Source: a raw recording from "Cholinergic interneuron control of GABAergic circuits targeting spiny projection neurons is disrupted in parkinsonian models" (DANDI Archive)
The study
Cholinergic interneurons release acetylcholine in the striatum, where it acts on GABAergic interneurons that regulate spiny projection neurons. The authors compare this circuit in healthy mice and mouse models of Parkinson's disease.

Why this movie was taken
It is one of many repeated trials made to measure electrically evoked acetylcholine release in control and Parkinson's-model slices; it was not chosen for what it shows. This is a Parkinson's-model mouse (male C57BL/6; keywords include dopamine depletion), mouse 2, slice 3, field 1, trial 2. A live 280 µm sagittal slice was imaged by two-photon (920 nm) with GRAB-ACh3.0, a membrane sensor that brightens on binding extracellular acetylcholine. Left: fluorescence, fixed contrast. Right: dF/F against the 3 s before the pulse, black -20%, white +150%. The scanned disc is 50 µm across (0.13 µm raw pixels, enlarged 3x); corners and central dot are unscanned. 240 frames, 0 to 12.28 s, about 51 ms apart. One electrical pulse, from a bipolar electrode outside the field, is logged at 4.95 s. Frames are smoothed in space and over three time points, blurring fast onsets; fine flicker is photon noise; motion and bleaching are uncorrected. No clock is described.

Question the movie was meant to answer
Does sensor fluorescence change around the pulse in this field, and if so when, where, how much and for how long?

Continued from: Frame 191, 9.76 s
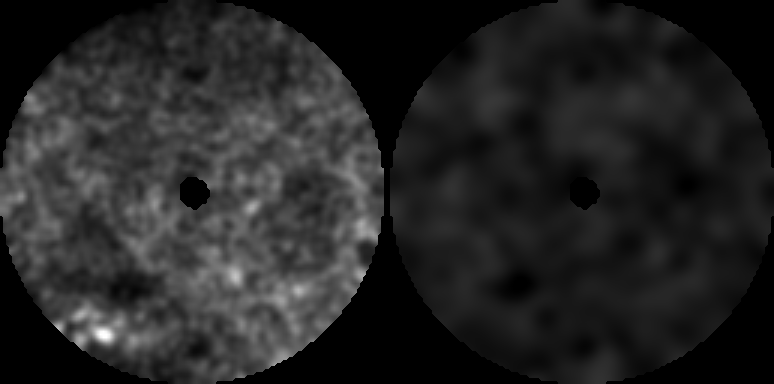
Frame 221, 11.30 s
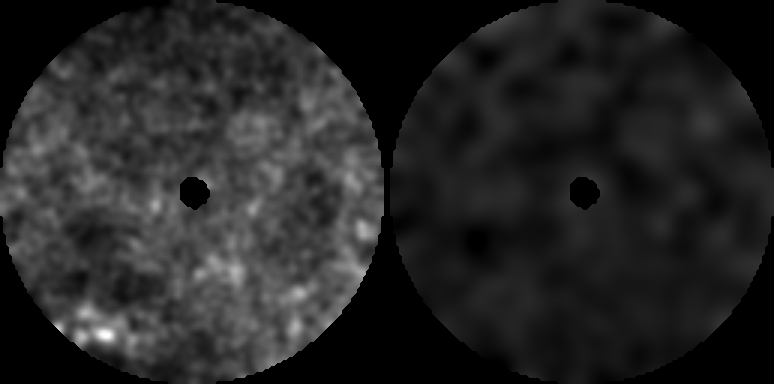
The neuropil stays at about its unstimulated level from 4.8 to 6.3 s after the pulse, with no renewed field-wide release of acetylcholine. GRAB-ACh3.0 dF/F remains within about 10% of zero in most places. The small lifts and dips, including a short streak at 10.28 s and another at 10.53 s in the dimmer neuropil, are gone or rearranged by the next sampled moment. Larger excursions in tissue with low resting fluorescence are expected if photon noise rather than release sets their size.

The dip I noted at 9.76 s is gone by 10.02 s, supporting noise there; a similar isolated dip at 11.30 s lies elsewhere. The bright spot and probable cell body keep their places, so focus has held. The field average stays 2-3% below its reference without falling further, so beyond this slow loss the single pulse left no measurable lasting change. Small or brief spontaneous release from cholinergic axons could still go undetected.

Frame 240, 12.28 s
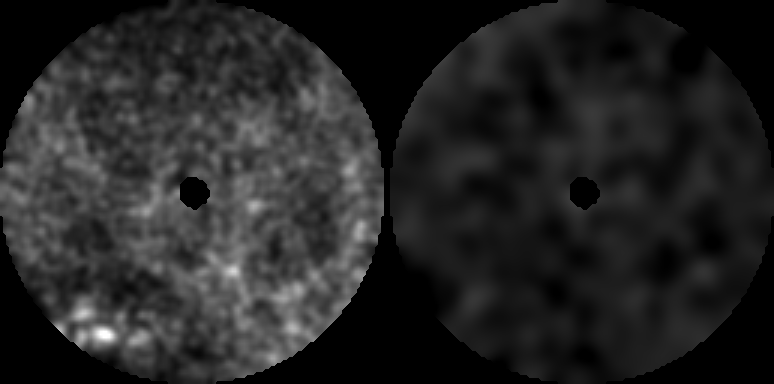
The neuropil ends the recording near its unstimulated level, with no renewed field-wide acetylcholine release up to 7.3 s after the pulse. GRAB-ACh3.0 dF/F averages about 3% below reference, as slow bleaching would give, and a dark spot in the dim neuropil and a light patch near the unresponsive zone at 11.97 s are both gone by 12.13 s, so they look like noise. The slightly coarser mottling at 12.28 s may arise because the last scan has no later one to be averaged with.

Over the whole trial, one pulse evoked a single broad release. Typical dF/F peaked near 60% within about 90 ms, halved by about 0.4 s and was within a few percent of baseline by 1.7 s, while one margin kept a small residue to about 2.5 s; one zone never responded. Cholinergic axons in this Parkinson's-model slice can therefore still release acetylcholine. The single control slice compared gave a larger, faster-decaying response, but other Parkinson's-model fields also did, so no group difference follows. The slow decay here exceeds what the sensor needs in those slices, which suggests some lingering acetylcholine in part of this field, though one trial cannot prove it.

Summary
Cholinergic axons running through striatal neuropil release acetylcholine, diffusion and acetylcholinesterase remove it, and GRAB-ACh3.0 on cell membranes reports what remains outside the cells. From 0 to about 4.8 s the neuropil showed no release above noise, only a slow sag of a few percent that probably reflects bleaching. The pulse logged at 4.95 s then triggered one broad release. The sensor signal already lifted in the inner field at 4.88-4.93 s; other slices show the same lead, which scan order and time averaging can explain. By 4.98 s most of the field had responded almost together, as expected if many release sites fired at once. Typical dF/F peaked near 60% at 5.04 s, with patches at 90-100%, and was probably already maximal one scan earlier. It fell to half by about 5.37 s, a third by 5.50 s, a fifth by 5.81 s and 2-5% by 6.6-6.9 s. One margin recovered more slowly, to about 7.4 s. No second field-wide release followed up to 12.28 s; the final level, about 3% low, fits the continuing slow sag.

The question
Yes, sensor fluorescence changes around the pulse, and the movie answers this clearly for the field as a whole. The rise appears at 4.93-4.98 s, peaks by 5.04 s at a field average of 58% dF/F, halves about 0.4 s after the pulse and is within a few percent of baseline by about 1.7 s, with a local residue to about 2.5 s. Most neuropil responds, while one zone of about 20 by 12 µm containing the brightest spot stays near zero. The answer is partial for exact onset and for the order of response across the field, because scan order and smoothing mimic an inner-first wave. One control slice and three other Parkinson's-model fields compared here peaked higher (76-100%) and decayed faster (half in 0.15-0.26 s from the peak, against 0.36 s), so this field is slow even within its own group and no disease effect can be read from it.

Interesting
First, a zone barely responded beside strongly activated neuropil, yet it is as bright at rest as its surroundings. Autofluorescent material or sensor that acetylcholine cannot reach would explain this; absent local release is also possible, because acetylcholine may spread only about 1 µm from its release sites (PMC8878708). I am moderately confident that much of its light is non-responsive. A saturating dose of acetylcholine would separate missing sensor from missing release, and imaging at another emission band would test autofluorescence.

Second, tissue beside the centre responded only about half to two-thirds as strongly as the rest. Its early fall is a scan-order effect shared by other slices, but the low amplitude is not. Fewer release sites or more non-responsive background could cause it; confidence is moderate. Repeated trials and staining for cholinergic terminals would test these.

Third, one margin kept much more of its signal: about 33% dF/F in its strongest part from 5.65 to 6.2 s, nearly half its peak, against about 5% around the centre. Other slices kept only 5-8% of their peaks, so sensor unbinding alone is unlikely to explain it. Slower clearance or prolonged release is plausible, with moderate confidence in the regional difference and low confidence in the cause; a change in focal depth or different sensor behaviour is not excluded. Repeats should show whether it recurs in place, a uniform puff of acetylcholine could compare local decay without evoked release, and partly inhibiting acetylcholinesterase would test whether clearance sets it.

